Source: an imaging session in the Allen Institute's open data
# Visual cortex at a sprint: V1 keeps time with racing stripes, and its deep cells set running against image motion

This mouse ran about 2.5 kilometres in 72 minutes. It was moving 97% of the time, at a median of 66 cm/s. For 26 of those minutes its wheel drove a pattern of stripes across a screen, and at that pace nine or ten stripes passed every second. An experiment designed to ask how cortex handles the visual consequences of running became a test of cortex near full speed.

Three things stand out. Four in ten neurons in the middle layer of primary visual cortex (V1) still kept time with stripes passing at more than ten a second, while the next visual area had largely let go of them. Cells pushed in opposite directions by running and by image motion, usually sought in the upper layers, were concentrated at the deepest level imaged in V1. And the animal did not brake when the stripes it was driving suddenly froze, although that event excited 29% of its V1 cells.

## The circuit and the experiment

V1 receives the thalamic relay from the eye mainly in layer 4, and passes it to layers 2/3 and 5 and on to higher areas such as the lateromedial area (LM). It also receives signals about locomotion. Some V1 cells fire when visual flow stops while a mouse runs (Keller and colleagues, 2012). On one account they report a prediction error: running excites them, the expected flow inhibits them, and a halt exposes the difference (Jordan and Keller, 2020). On another they simply prefer slow or still images, and running amplifies their response (Muzzu and Saleem, 2021). Whether amplification is enough remains disputed (Vasilevskaya and colleagues, 2023).

The animal was a head-fixed, 104-day-old male with no task or reward. Its neurons, excitatory and inhibitory alike, carried the fast calcium indicator jGCaMP8s in their cell bodies. Two-photon imaging followed 1,323 cells in V1 and 844 in LM, at four depths in each; the two sites viewed parts of the screen about 20° apart. In V1, the planes at 69 and 183 µm probably lie in layer 2/3, the small packed cells at 305 µm in layer 4, and the larger cells at 400 µm in upper layer 5. Activity is given as percentage change in fluorescence (ΔF/F).

In the "closed loop" period, vertical stripes moved with the wheel. They were interrupted for 0.35 s in four ways, 35 times each: a halt, a blank grey screen, or a turn by 45° or 90° to stripes drifting at 2 Hz. Later, a "playback" period showed prerecorded motion unrelated to the wheel, with eight of each interruption. Briefly flashed gratings before and after the closed loop revealed each cell's ordinary preferences. All measurements below come from this one session.

## Speed changes which cells are active

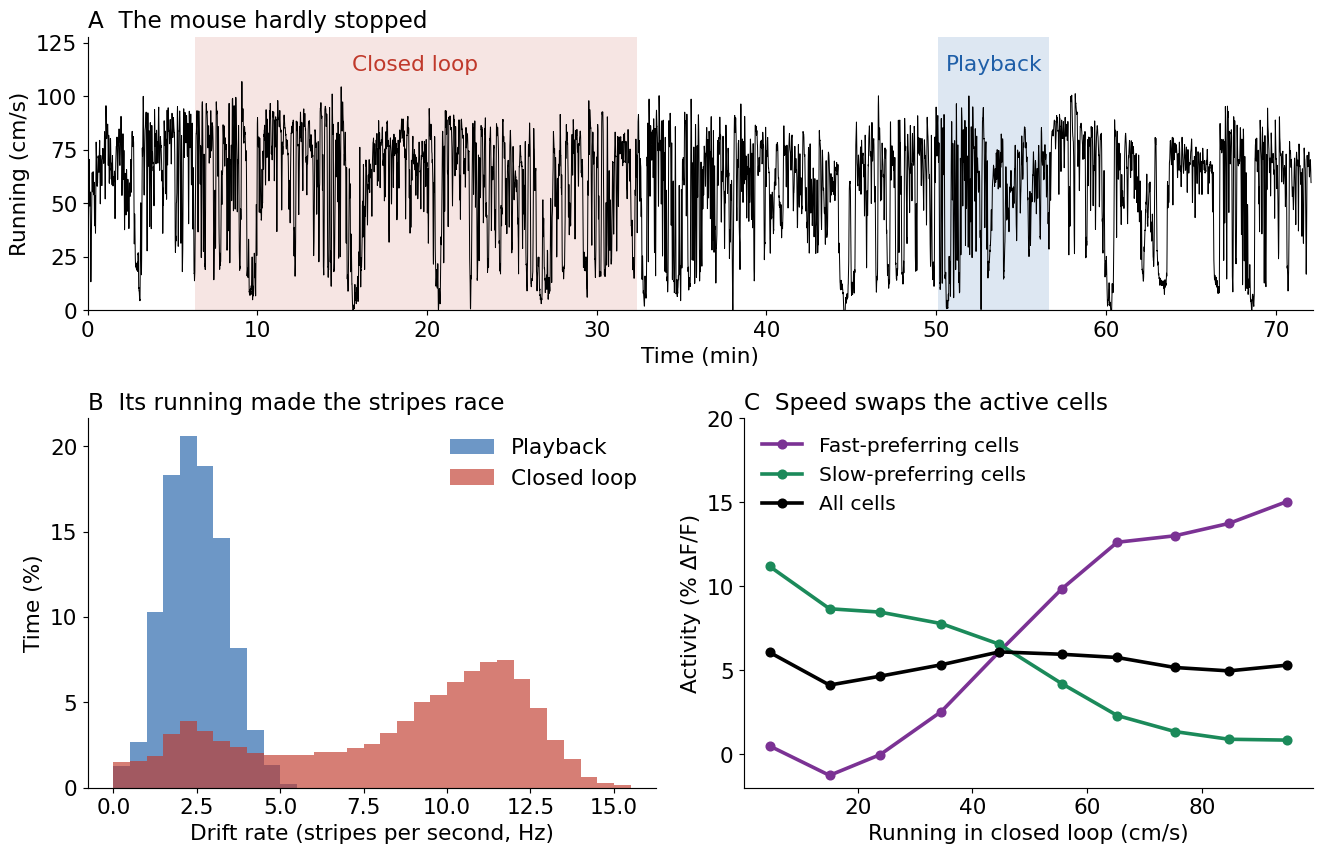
In closed loop the stripes drifted at a median of 9.5 Hz, about 240 degrees of visual angle per second. They advanced in 30 uneven steps a second, so the fastest motion was jerky. Playback drifted at only 2.4 Hz (panel B), a fourfold gap that matters later.

Average activity hardly registered the sprint. It was 4.9% below 20 cm/s and 5.1% above 70 cm/s. Beneath that flat mean, 26% of cells became more active with speed and 45% became less active. The two groups changed places near 45 cm/s, or about 6 Hz (panel C).

Each cell's relation to speed held from the first half of the closed loop to the second (correlation across cells, 0.93). It only weakly resembled the same cell's relation to running when the wheel controlled nothing (0.13 to 0.35). Most of the exchange therefore probably reflects preferences for how fast the image moves. Local inhibition that scales with total activity could hold the mean steady while the membership turns over, though that is a guess.

## The middle of V1 keeps time with the stripes

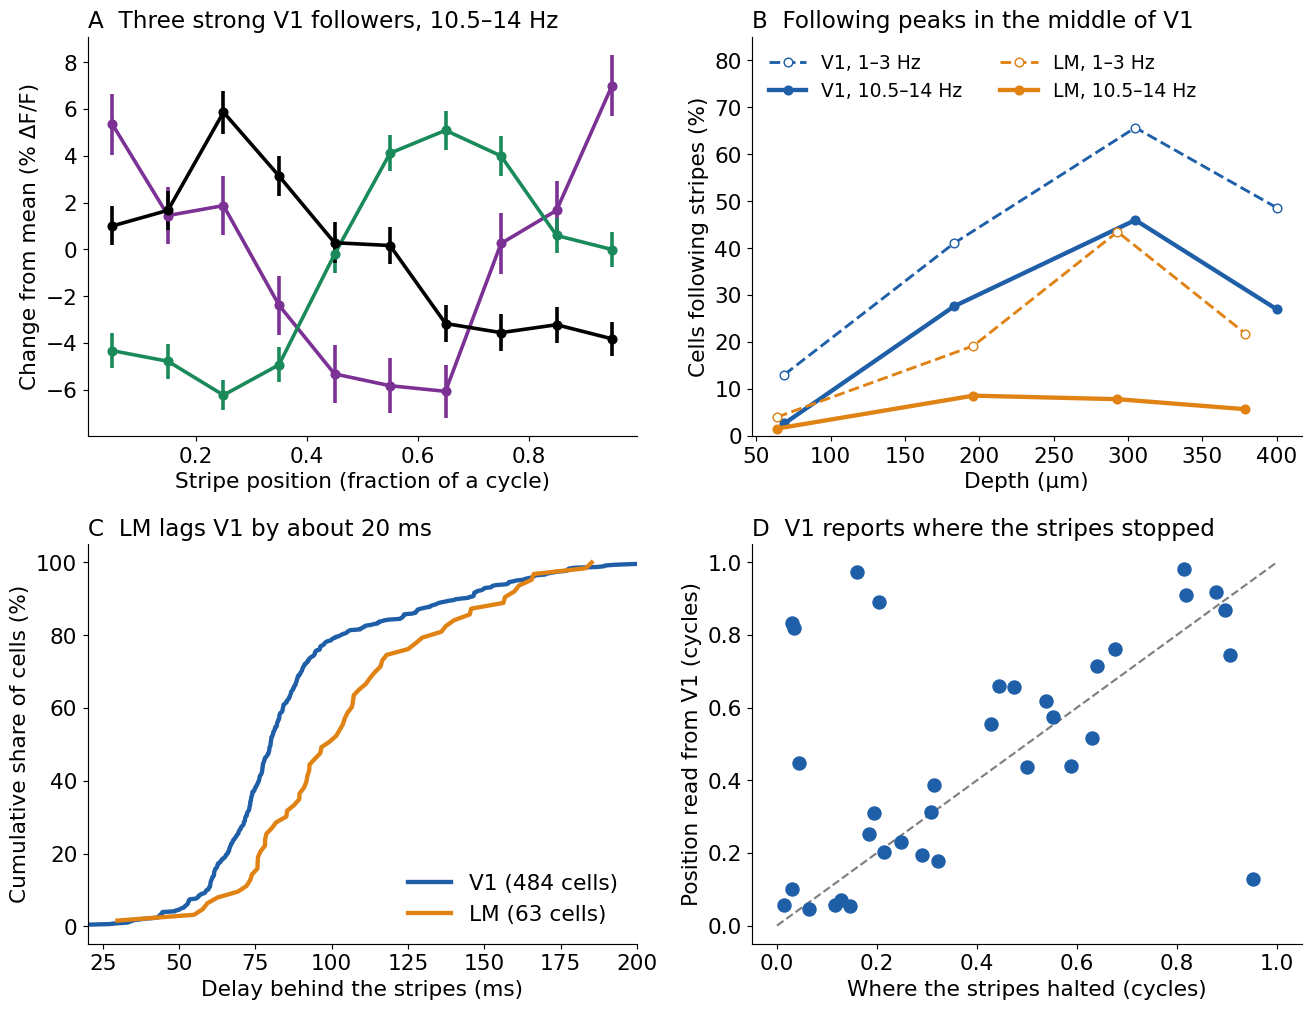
Averaged over thousands of stripes, many cells rose and fell in step with the pattern, each at its own point in the cycle (panel A). The rhythm was measurable even when it outran the microscope's 9.5 frames a second, because the stripe position was known for every frame. At top speed it was faint, about ±2% ΔF/F in a typical follower. Even so, one frame of V1's middle plane gave the stripe position with a median error of 0.14 of a cycle, against 0.25 by chance.

At 10.5 to 14 Hz, 46% of V1 cells at 305 µm still followed the stripes. The share was 28% at 183 µm, 27% at 400 µm and 3% in the shallowest plane; chance would give about 0.1%. LM followed slow stripes fairly well but lost the fast ones. In its middle plane the share fell from 43% at 1 to 3 Hz to 8% at the highest rates, whereas V1's fell only from 66% to 46% (panel B). Some of these cells were following the slower flicker that the uneven steps created. The fast rhythm itself was carried by 40% of V1's middle plane, 19% of the planes just above and below it, and 3% of LM.

The loss is not simply weak signal in LM. Among cells that followed slow stripes with similar, moderate strength, 47% in V1 and 17% in LM also followed fast ones. Nor is the rhythm stray light from the screen: preferred stripe positions were spread around the whole cycle, and the rhythm survived removal of the surrounding tissue's signal.

The rhythm also suggests the order of activity. V1 cells trailed the stripes by a median of 78 ms at 305 µm, 81 ms at 183 µm and 86 ms at 400 µm. LM's few followers trailed by 99 ms, about 20 ms behind V1 as a whole (panel C), or 12 ms with the flicker set aside. These delays include the indicator's own lag. The order was different when a preferred grating suddenly appeared: LM cells at 196 µm reached half their peak in 0.10 s, ahead of V1's middle plane at 0.15 s, although LM's own middle plane took 0.17 s. Part of LM can thus signal quickly that something has appeared while being slow to say where the stripes are.

The likely mechanism is the classical one. Cells close to the thalamic input have separate light and dark zones in their receptive fields, so their drive rises as each stripe crosses. Later cells pool inputs with different preferred positions and delays, and the fastest rhythms cancel first.

## Interruptions mostly recruit cells that like the new picture

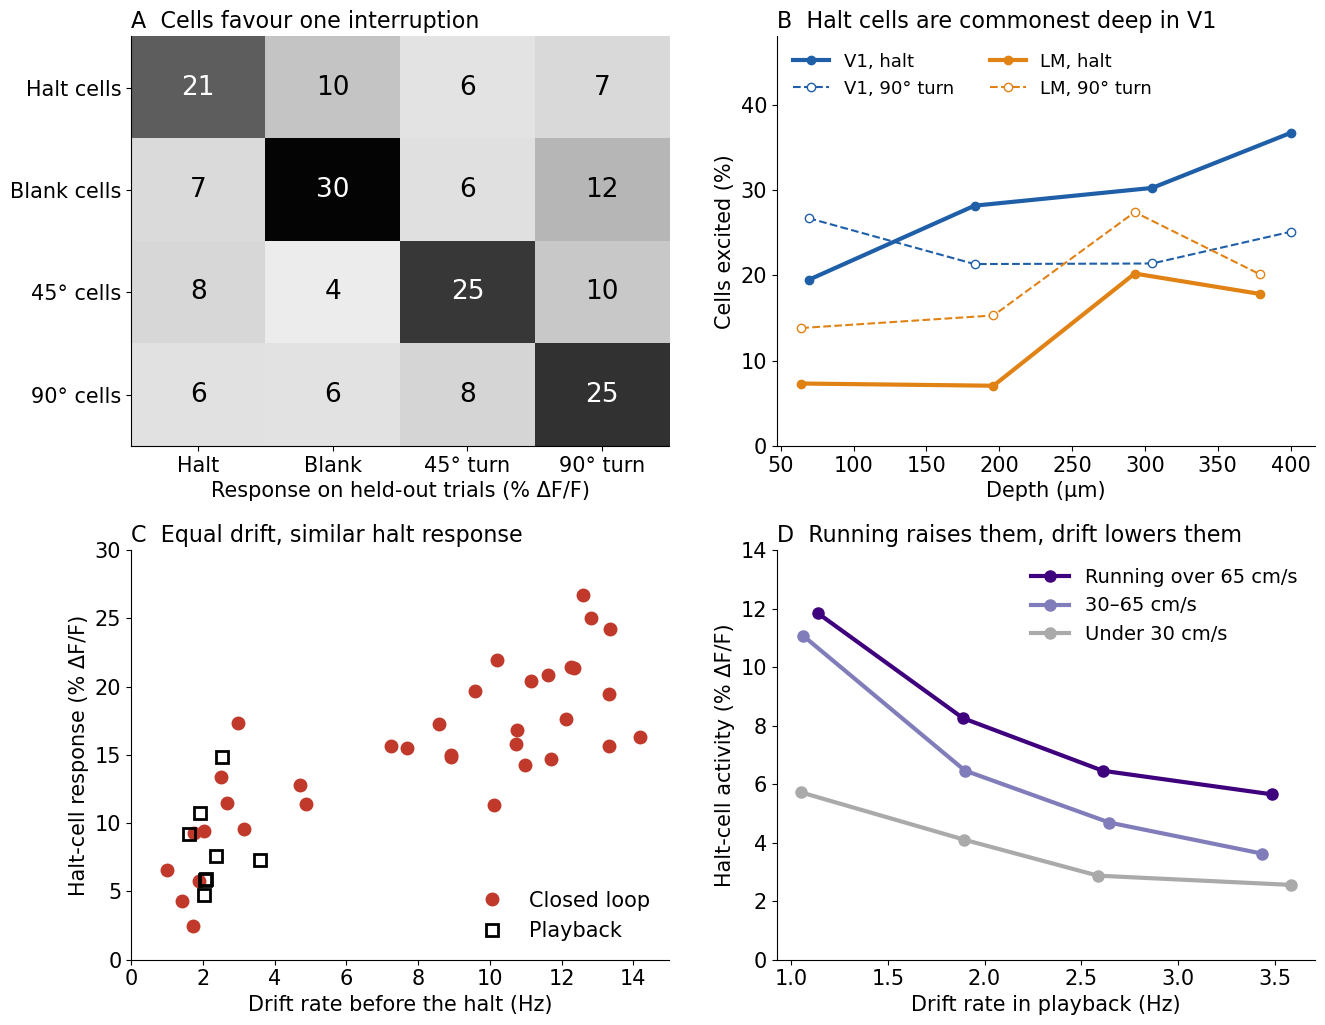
Halts excited 23% of all cells, blanks 16%, and the two turns 21% and 22%. Each event also suppressed 8 to 17%. The excited populations reached half their peak within 110 to 140 ms.

They were largely different populations. Of 1,071 cells excited by anything, 593 answered just one event. Only 43 answered all four, more than the four or so expected from independent responses but just 2% of the population. On average, cells picked on some trials and tested on others responded at least twice as strongly to their own event as to any other (panel A).

Ordinary vision predicted who would respond. A cell that was more active for a flashed picture than for the racing stripes tended to fire when that picture interrupted them. Across cells this correlation was 0.69 for halts, 0.80 for 45° turns and 0.77 for 90° turns, against 0.30 or less for the wrong picture. The halt response even carried the position of the frozen stripes. Each V1 cell's preferred position during slow drift was enough to read out where the pattern had stopped, with a median error of a tenth of a cycle against a quarter by chance (panel D of the stripe-following figure; the axes wrap around).

Blank responses were poorly predicted (0.39), which leaves room for something more. But a picture was not much more effective as an interruption than as a flash. In the cells most active across both settings, halts and blanks evoked 0.9 to 1.0 times the flashed level, and turns 1.2 to 1.3 times. Surprise could add that small extra for turns, but so could a rebound from prolonged fast motion.

## Running and image motion pull against each other, most clearly deep in V1

The 502 cells excited by halts responded almost twice as strongly in closed loop as in playback, 15.3% against 8.3%. This looks like a cortex that knows when it controls the world. But the response grew steeply with the speed of the motion that was interrupted (rank correlation 0.79), which in closed loop was also the speed of the legs. The twelve closed-loop halts that came at drift rates under 5 Hz gave 9.5%, indistinguishable from the eight in playback (panel C above). The gap could therefore arise simply because this mouse made its own stripes much faster than the recording. A role for control is not excluded, since matching drift left running unmatched: a median of 18 cm/s in those twelve halts, against 64 cm/s in playback.

Playback did reveal the other ingredient of an error signal, because there running and drift varied independently. Between interruptions, halt cells rose from 3.4% activity at slow running to 7.7% at a sprint. They fell from 10.8% at the slowest drift to 4.1% at the fastest (panel D). They were most active when the legs were fast and the world was slow. Pupil size and measured eye movements did not account for this. Both effects were significant in 19% of halt cells, against 4% of other cells.

The surprise is where this opposition lay. At 400 µm in V1, 85 of 259 cells were moved in opposite directions by running and drift, and only 13 in the same direction. That is a third of the plane, against about a tenth of the V1 cells above it. Both polarities were present: 52 cells rose with running and fell with drift, and 33 did the reverse. The more running raised a cell there, the more drift lowered it, with a correlation of −0.57 even when the two effects came from different halves of playback. In the other seven planes the correlation lay between about −0.3 and +0.1.

Halt cells themselves also became commoner with depth, from 20% of the shallowest V1 plane to 37% of the deepest, as did blank cells, from 12% to 21%. Cells answering the 90° turn showed no such gradient, so deep responses were not merely easier to detect (panel B). Halt cells were half as common in LM as in V1, 14% against 29%. Jordan and Keller, recording membrane voltage, found the opposing arrangement in layer 2/3 and not in deeper layers. Here it is strongest in what is probably upper layer 5, although the layer is inferred from depth and cell size alone.

The push from running depended on what was in view, which argues against a literal subtraction of flow from running. In the short grey gaps between flashed gratings, running did not excite halt cells: their activity was 7.0% at slow running and 5.8% at a sprint. Nor did it raise their response to brief flashes of drifting vertical stripes. Later, on a screen blank except for one small, distant patch, it lifted them from 3.0% to 4.2%, about a quarter of its effect in playback. My best guess is that running strengthens or sustains the visual drive to cells that prefer slow motion. Such a circuit would yield a usable signal that the world is moving too slowly, without holding an explicit prediction. A prediction that operates mainly when there is something to track would also fit.

## The mouse brakes for tilted stripes but runs through halts

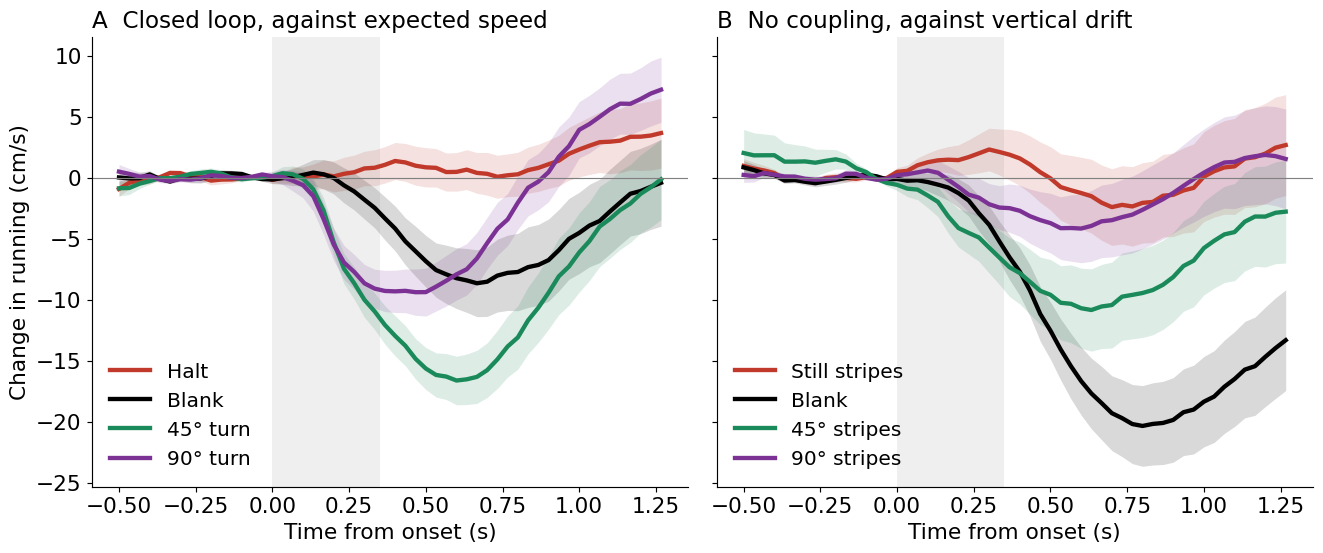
A halt is the purest break in the link between legs and image, yet it caused no braking. Between 0.3 and 0.9 s after a halt, speed was 0.7 ± 1.5 cm/s above what the preceding strides predicted (mean and standard error). If anything the mouse then pressed on, running 6 ± 3 cm/s faster than expected one to two seconds after the halt. By contrast, it slowed by 14 cm/s after a 45° turn, 6 cm/s after a 90° turn and 7 cm/s after a blank. Braking for turns began within 0.2 s (panel A).

Much the same happened when gratings were flashed with no link to the wheel (panel B). Compared with drifting vertical stripes, still stripes changed nothing, 45° stripes slowed the mouse by 9 cm/s and a missing grating by 15 cm/s. The slowing for 90° stripes, 3 cm/s, was not reliable. The 45° tilt slowed the animal whichever way it drifted, whereas its mirror image did not. The effects of tilt and blank were already present before the day's closed loop began. In a later, gapless stream of gratings the tilt again slowed the mouse, by 4 cm/s, although in that setting still stripes did so too.

Braking therefore did not depend on the animal controlling the image. The tilt may act as a cue to slope or posture, but that is speculation, and nothing here shows that cortex carries the command. What the session does show is that a large cortical mismatch response need not lead to an immediate correction of stride.

## Some V1 cells are busiest when the screen turns grey

Fifteen percent of V1 cells, and 8% of LM cells, were less active during flashed gratings than in grey pauses of a second or so between them. They were enough to reverse the average in V1's middle plane, which ran at 10.8% on grey and 8.5% on gratings. LM's middle plane behaved conventionally, at 4.7% and 9.2%.

The suppression depended on orientation. V1 cells identified this way early in the session showed, half an hour later, 19% activity on grey, about 10% with vertical stripes and 1% with horizontal ones. Three quarters of the suppressed V1 cells were most spared by stripes at or near vertical, an exaggeration of a general bias: 61% of the other V1 cells also favoured those orientations. Their activity in the pauses did not depend on running speed. Suppressed cells made up 27% of the cells excited by blanks in closed loop, against 10% of the rest, so part of the response to a vanished pattern is probably release from inhibition.

Neurons suppressed by contrast are known in mouse V1, notably among VIP interneurons (Millman and colleagues, 2020), but cell types cannot be separated here. These cells might be tonically active, vertically tuned neurons that other orientations inhibit. A rebound after each grating may contribute, since they averaged only 8% over five minutes of nearly blank screen. A faint vertical feature in their part of the nominally blank view could also be driving them, and cannot be excluded.

## Activity settles in seconds; preferences shift over half an hour

When the closed loop began, population activity jumped and then relaxed with a time constant of about 7 s. The mouse broke into a sprint at that moment, but the sprints that followed brought no such jump. Three later switches to continuous stimulation gave time constants of 2 to 8 s. Responses to the interruptions, by contrast, hardly wore off. At equal running speed, the halt response changed by 1 ± 14% across the 26 minutes. The largest decline, 16 ± 9% for the 90° turn, was not reliable.

Preferences were recognisable but not fixed. Among the 1,179 cells that were both excited by gratings and selective among them, tuning curves correlated at 0.78 between the halves of one test period, and at 0.57 between periods on either side of the closed loop. V1's middle plane changed most, from 0.78 to 0.41. Horizontal eye position and changes in cell brightness did not explain the drop, though the focus drifted by 4 to 8 µm over the session. Even so, 86% of sharply tuned cells kept their preferred orientation within 22.5°, and the median change was 8°.

Part of the change had a direction. V1 cells that preferred tilts of roughly 10° to 55° from vertical moved toward vertical, the orientation they had just watched for 26 minutes, by a median of 4.7° (95% interval 3.3° to 6.5°; 268 cells). They converged from both sides, which a rotation of the eye would not produce. The shift was 3.3° when only fast-running trials were compared. LM cells showed no reliable shift.

Brief adaptation tends to push preferences away from the adapting orientation, while long exposure can attract them, as reported after 12 minutes in anaesthetised mice (Jeyabalaratnam and colleagues, 2013). Strengthening of the inputs that the vertical stripes kept active would explain the shift here. With no comparison session lacking those stripes, the passage of time remains a rival.

## What this animal adds

At a sprint, V1 remained closely tied to the picture. Its middle layer kept time with the stripes, its responses to interruptions said what had appeared and where, and the apparent advantage of self-generated motion could be accounted for by faster drift. On top of that visual signal, running and image motion worked against each other in a minority of cells, most clearly in deep V1. Whether that depth is typical, or belongs to an animal that almost never stood still, cannot be settled from one mouse and one deep field of view.

